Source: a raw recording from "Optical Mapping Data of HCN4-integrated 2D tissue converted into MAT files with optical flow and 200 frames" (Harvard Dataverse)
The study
High-speed optical mapping of cultured 2D cardiac tissue described as HCN4-integrated (HCN4 is a pacemaker channel). The project README lists neonatal rat ventricular cardiomyocytes and calcium imaging; both are inferred to apply here. The indicator, location of the HCN4 cells, and any pacing or drug are not recorded.

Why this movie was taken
It is one of 25 recordings deposited with optical-flow variables (not shown here). Most recordings sharing a code appear to be repeats of one tissue; the code may mean dish or camera position. It was not chosen for its content. Single grey panel: the authors' normalised signal, brighter meaning higher intracellular calcium (inferred), contrast fixed from -0.4 (black) to 1.0 (white). It shows change over time, not anatomy or single cells; dark grey can be resting tissue or no tissue. Baseline was removed, apparently by a temporal high-pass filter, so darkening after a bright phase and slow recovery can be artefacts. A 3 x 3 pixel spatial filter is listed. The 300 frames are each the mean of two stored frames (201-800 of 4,000); 164 x 164 px enlarged 2x. Frame rate and scale are unknown.

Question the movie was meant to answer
How does the calcium signal change over time and across the field in this tissue?

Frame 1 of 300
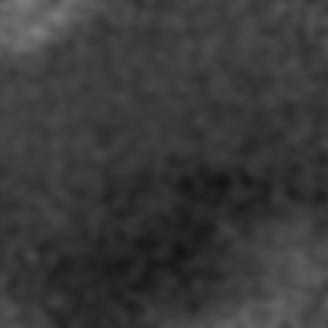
The tissue is a sheet of cultured heart muscle cells, inferred to be neonatal rat ventricular myocytes, that normally works as one electrically coupled unit. In such sheets, an action potential opens L-type calcium channels, the entering calcium triggers further release from the sarcoplasmic reticulum through ryanodine receptors, and SERCA and the sodium-calcium exchanger then clear it. Gap junctions pass depolarising current to neighbours, so each beat travels as a wave of raised calcium. HCN4 carries the inward "funny" current that drives pacemaker cells toward threshold, so HCN4-bearing cells could set the rhythm, although their location here is unknown. The recording asks where calcium rises first, how it spreads and how regularly it repeats.

At this moment most of the sheet is probably between beats, with a low, nearly uniform signal and no sharp wavefront. Calcium signal is modestly higher in two patches at opposite margins of the field, separated by a darker band. These could be activation arriving or the tail of an earlier transient; one frame cannot give the direction. The band's signal lies below the normalised baseline, which may be filter undershoot after a previous beat rather than unusually low calcium.

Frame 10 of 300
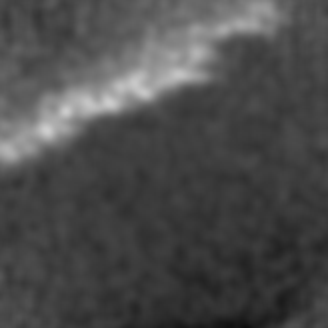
A new beat is crossing the sheet as a propagating calcium wave. It entered at one corner, where the earlier faint patch was, and its front has advanced obliquely toward the opposite corner. That resolves the earlier ambiguity: this patch was activation arriving, while the opposite one, which faded steadily, was probably the tail of the preceding wave. One wave thus entered as another was finishing, suggesting repeated activation from a source outside the field, whether pacemaker, pacing or re-entry.

The sharp leading edge fits cells firing as current arrives through gap junctions, then releasing stored calcium. Behind it the signal soon falls, consistent with SERCA and exchanger clearance, though high-pass filtering may exaggerate the narrow band. The front advances more slowly in the later frames, becoming dimmer and ragged, with a step where its far end lags. Uneven coupling or incomplete recovery from the previous beat could explain this; no block is visible yet.

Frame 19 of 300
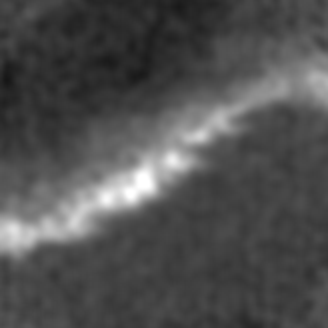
The calcium wave keeps moving as one connected front, now spanning the field from one margin to the other and reaching roughly mid-field. The lagging far end has caught up: the step flattened, and the front there bent forward as it reached the margin. The earlier raggedness was therefore a local delay rather than the start of block, and the coupled cells ahead are recovered enough to fire.

Along the front, the bright spots change from frame to frame. Neighbouring patches probably rise at slightly different times or by different amounts, though noise and normalisation could contribute. The far portion remains dimmer, perhaps because calcium release is smaller there or tissue and dye differ.

Behind the front, the signal has dropped below baseline; this fits clearance, with filter undershoot likely deepening it. In the corner ahead, the earlier dark zone has largely returned to mid-grey, as expected for the wake of the previous wave. The source remains out of view.

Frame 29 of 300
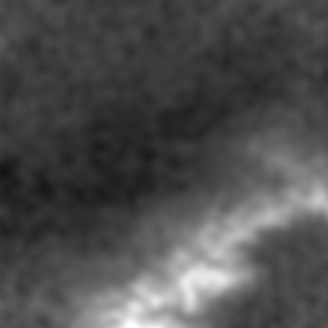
The calcium wave has crossed most of the sheet and is leaving it: one end has passed beyond the field, while the rest still advances toward the opposite corner. Cells ahead keep being recruited, so this beat still shows no sustained block.

Conduction was locally uneven near the other margin. An arm of the front ran ahead along that margin, leaving a pocket of quiet tissue between it and the main front until the two arms closed and the pocket lit up, about two frames later than the average of the tissue on either side. Weaker coupling or slower recovery there could have delayed firing, or the pocket may simply be where two arms meet. A patch around it then stayed bright behind the front because it fired late: its calcium signal lasts about as long as elsewhere, roughly four frames at half height, so slower clearance is not needed.

Elsewhere the active band has become broader and more ragged. Cells there have transients no longer than those near the entry side, but the front now sweeps over them about 1.4 times faster, so more cells are active at once. The dark wake follows the wave, while the corner where it entered has returned to mid-grey; part of that recovery may be the filter. No next wave is clear there yet.

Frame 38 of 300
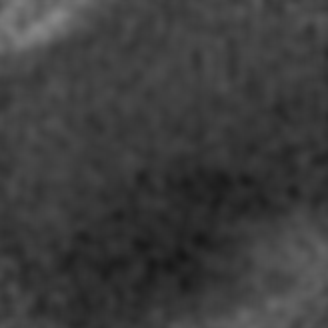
The sheet finishes one beat and starts the next. The last quiet cells, in the far corner, were recruited from two sides as the wave closed around them. Where a front curves inward like this, several activated neighbours feed current into the same resting cells, which should help them fire. The corner filled within a few frames with no sign of block, then its calcium signal fell quickly to a faint residue, consistent with reuptake and extrusion, though the filter may sharpen the fall.

As that residue fades, calcium rises again in the original entry corner, with a similar oblique edge. The field now closely resembles the first frame, supporting the reading that its two patches were an arriving wave and a departing one. The cycle is therefore roughly 37 displayed frames, from one repeat only. The shared entry site suggests a stable source or route beyond the field; an HCN4 pacemaker, pacing and re-entry all remain possible. The new front is still dim, probably because its cells have only begun releasing calcium.

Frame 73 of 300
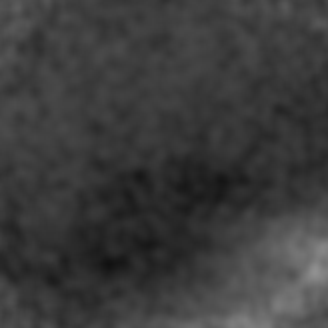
The sheet has conducted one further complete beat along nearly the same route, which strengthens the case for a stable source or circuit beyond the field. The calcium front entered at the same corner, swept obliquely across, and closed around the opposite corner, where the last cells are now recovering. Its advance along the near margin was uneven: it slowed at two places, taking about 2.5 frames over distances it crossed elsewhere in one to two, and did so at the same two places as in the previous beat. The next wave is not yet clear at the entry corner; this fits a cycle near 37 displayed frames, sampled slightly earlier than in the previous note.

The local delay near the far margin recurred too. The front again bent forward along that margin and enclosed a quiet pocket before those cells were recruited, again about two frames late. Repetition argues against a chance failure, but because both waves took the same route it cannot separate weaker coupling or fibre alignment in the pocket from slow recovery every beat, or from the way two arms of this wave meet there. No block or clear beat-to-beat alternation is evident. Regularity alone still cannot separate HCN4 pacemaking, external pacing and stable re-entry.

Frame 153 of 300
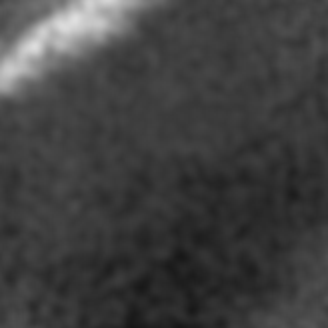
The sheet is still conducting every beat, about two beats later, with no sign of block, but its rhythm is slowing slightly. Its calcium front again swept from the usual entry corner, and the next wave is now entering with a similar curved edge. The interval between waves has grown from 37.0 displayed frames at first to about 37.3, then 37.7, and the wave now entering comes about 38 frames after the last. The route and the pattern of slow and fast stretches are unchanged, so the extra time is probably added at the source or on the way into the field.

The quiet pocket near the far margin was again enclosed, then filled from both sides, still about two frames late. It therefore depends on something that stays constant from beat to beat, either the local tissue or the geometry of this wave's two arms. Fresh waves still meet cells able to fire, implying that excitability and stored calcium recover enough between beats.

The constant route makes a drifting re-entrant circuit less likely. An anchored circuit or HCN4 pacemaking could both slow gradually; a pacer held at a fixed rate would need a growing delay before the wave reaches the field.

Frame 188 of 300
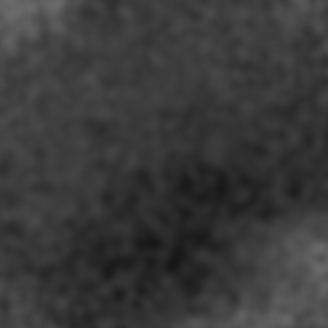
The sheet has conducted another complete beat and is back between waves: the far corner holds a fading residue of calcium while a faint rise, probably the next activation, appears at the usual entry corner. The state resembles frame 38, four cycles earlier, but is slightly earlier in phase, because those four cycles took about 151 frames rather than four times 37. The latest cycle is close to 38 frames, so the slower rhythm persists while the route stays the same.

The front again slowed at the same two places along the near margin, while near the other it bent around the lagging pocket, which was filled soon afterward. The last cells were then enclosed by a curved front, with no lasting block. Uneven steps that recur at the same sites suggest lasting differences in coupling or fibre alignment along the near margin.

Crossing the field takes most of a cycle, about 33 frames, so successive waves are spaced roughly one field apart. Each region is bright for only about four frames at half height, leaving a long interval in which channels and calcium release can recover, probably helping conduction stay reliable. The source is still unseen.

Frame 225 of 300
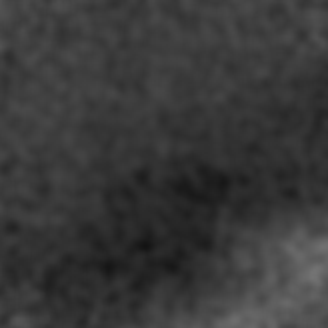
The sheet has carried one more complete beat along the same route, still at the slower rhythm. The far corner again holds fading calcium, slightly stronger than 37 frames ago, while the entry corner has barely begun to rise. Both differences place the tissue at least one frame earlier in its cycle, which fits a cycle of about 38 frames, longer than the 37 of the first beats. The lengthening is small, and calcium peaks are as high as before, so it gives no sign of failing release.

The beat also shows the local calcium cycle: near the entry side, cells light up abruptly at the front, dim behind it and fall below baseline within about ten frames, then return to an even resting level. A sharp front with a graded tail fits rapid ryanodine-receptor release followed by slower SERCA and exchanger clearance, although filtering may shorten the apparent decay.

The pocket near the far margin was again enclosed by activated cells before it filled, and a faint signal lingered there, consistent with late firing. Its repeated recruitment suggests delayed but dependable conduction.

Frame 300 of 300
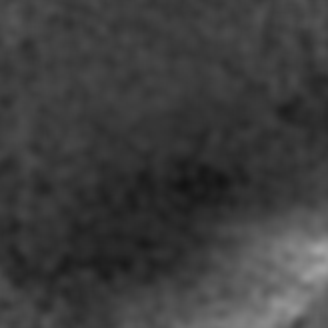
The sheet has carried two more beats by the same route, each arriving later than the early rhythm would predict. The two latest cycles are about 38.5 and 38.2 displayed frames, against 37.0 for the first, so the rhythm has slowed by nearly 4% over the recording. Seventy-five frames after the previous note, calcium in the far corner is therefore brighter and the entry corner shows no clear new rise. The last cells have already fired: even the extreme corner peaked a frame or two ago, but it gives only a weak signal on every beat, so it looks quiet beside its brighter neighbours.

The time to cross between fixed sites has changed by only about half a frame, far less than the nearly six frames by which the eighth beat lags the first rhythm. The source, or conduction before the field, has therefore slowed, while the sheet itself conducts almost as before. Calcium peaks are nearly constant, which argues against fatigue.

The front again hooked around the lagging pocket, which then filled, so conduction succeeds there on every beat. Overall, one-way waves repeat with reliable calcium cycling and coupling. A gradual slowing fits an HCN4 pacemaker or an anchored re-entrant circuit more readily than pacing at a fixed rate, but the source was never in view.

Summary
This sheet of coupled heart cells, inferred to be neonatal rat ventricular myocytes, conducts repeated one-way calcium waves. In such tissue, current through gap junctions brings each cell to threshold, calcium entry triggers sarcoplasmic-reticulum release, and SERCA and sodium-calcium exchange then clear it. Eight fronts pass the same point on one margin, at about frames 13, 50, 87, 125, 163, 201, 239 and 277. Each beat enters at one corner, spans mid-field (frame 19) and reaches the last cells of the opposite corner roughly 33 frames after entry. A pocket near the far margin fires about two frames late but is always recruited, with no sustained block. Calcium falls quickly behind the front, lasting about four frames at half height; the later dip below baseline is probably partly filter undershoot. The cycle lengthens from 37.0 to just over 38 frames. By frame 300 the eighth wave has reached its last cells in the far corner and is fading.

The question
The movie answers this clearly for pattern, only partly for mechanism. Calcium rises first at one corner, travels obliquely as a connected, locally uneven front, and ends at the opposite corner (frames 1, 10, 19, 29, 38). The sequence repeats by the same route, with nearly constant peak calcium and no alternation over eight beats, while the interval between beats slowly grows (frames 73, 153, 188, 225, 300). The source is never in view, so HCN4 pacemaking, external pacing and anchored re-entry all remain possible, although pacing at a fixed rate fits the gradual slowing less well. Both focal and re-entrant activity have been mapped in neonatal rat sheets, and a re-entrant example there was very regular (PMC4452796), so regularity does not decide. Without frame rate or scale, beating rate and conduction speed cannot be given, and filtering prevents firm claims about resting calcium or decay time.

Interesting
1. The cycle lengthens by nearly 4%, while crossing time between fixed sites grows by only about half a frame. The source, or conduction upstream of it, is probably slowing; cooling or dye effects could contribute. Confidence in the lengthening is high, as almost every part of the field shows it, but its cause is open. Timing activation across all 4,000 stored frames, then repeating with temperature control and an HCN blocker such as ivabradine, would test this.

2. The same pocket fires late on every beat, but this may reflect the wave's shape rather than faulty tissue. Recordings 1218 and 1222, apparently of the same field, show the same delay at a cycle of about 58 frames, which argues against slow recovery. In recording 1230, where waves first also enter from another side, the latest site lies elsewhere and moves as the route changes, as expected where two arms of a wave meet. The front's two slow stretches along the near margin recur in all four recordings and are better candidates for weak coupling or fibre misalignment. Pacing from several sides, with connexin-43 and actin staining afterwards, would test both.

3. Recording 1230 suggests that more than one source or route can drive this sheet. Waves from a second side, repeating about every 43 frames, give way to waves from the usual corner at about 36 frames, as expected when the faster rhythm captures the tissue. This is moderately certain, since both sources lie outside the field. Imaging the whole dish and locating the HCN4 cells would show whether the usual corner faces them.

4. Some small sites, including one on the near margin, give the strongest signal on every beat and in all four recordings; that margin site also shows the deepest undershoot of those along its line, as a filter would produce after a tall peak. Cells there may release more calcium, or differ in density or dye loading. The sites are clear, but normalisation makes the cause uncertain. Unfiltered ratiometric calcium imaging, with caffeine to measure stored calcium, would test it.

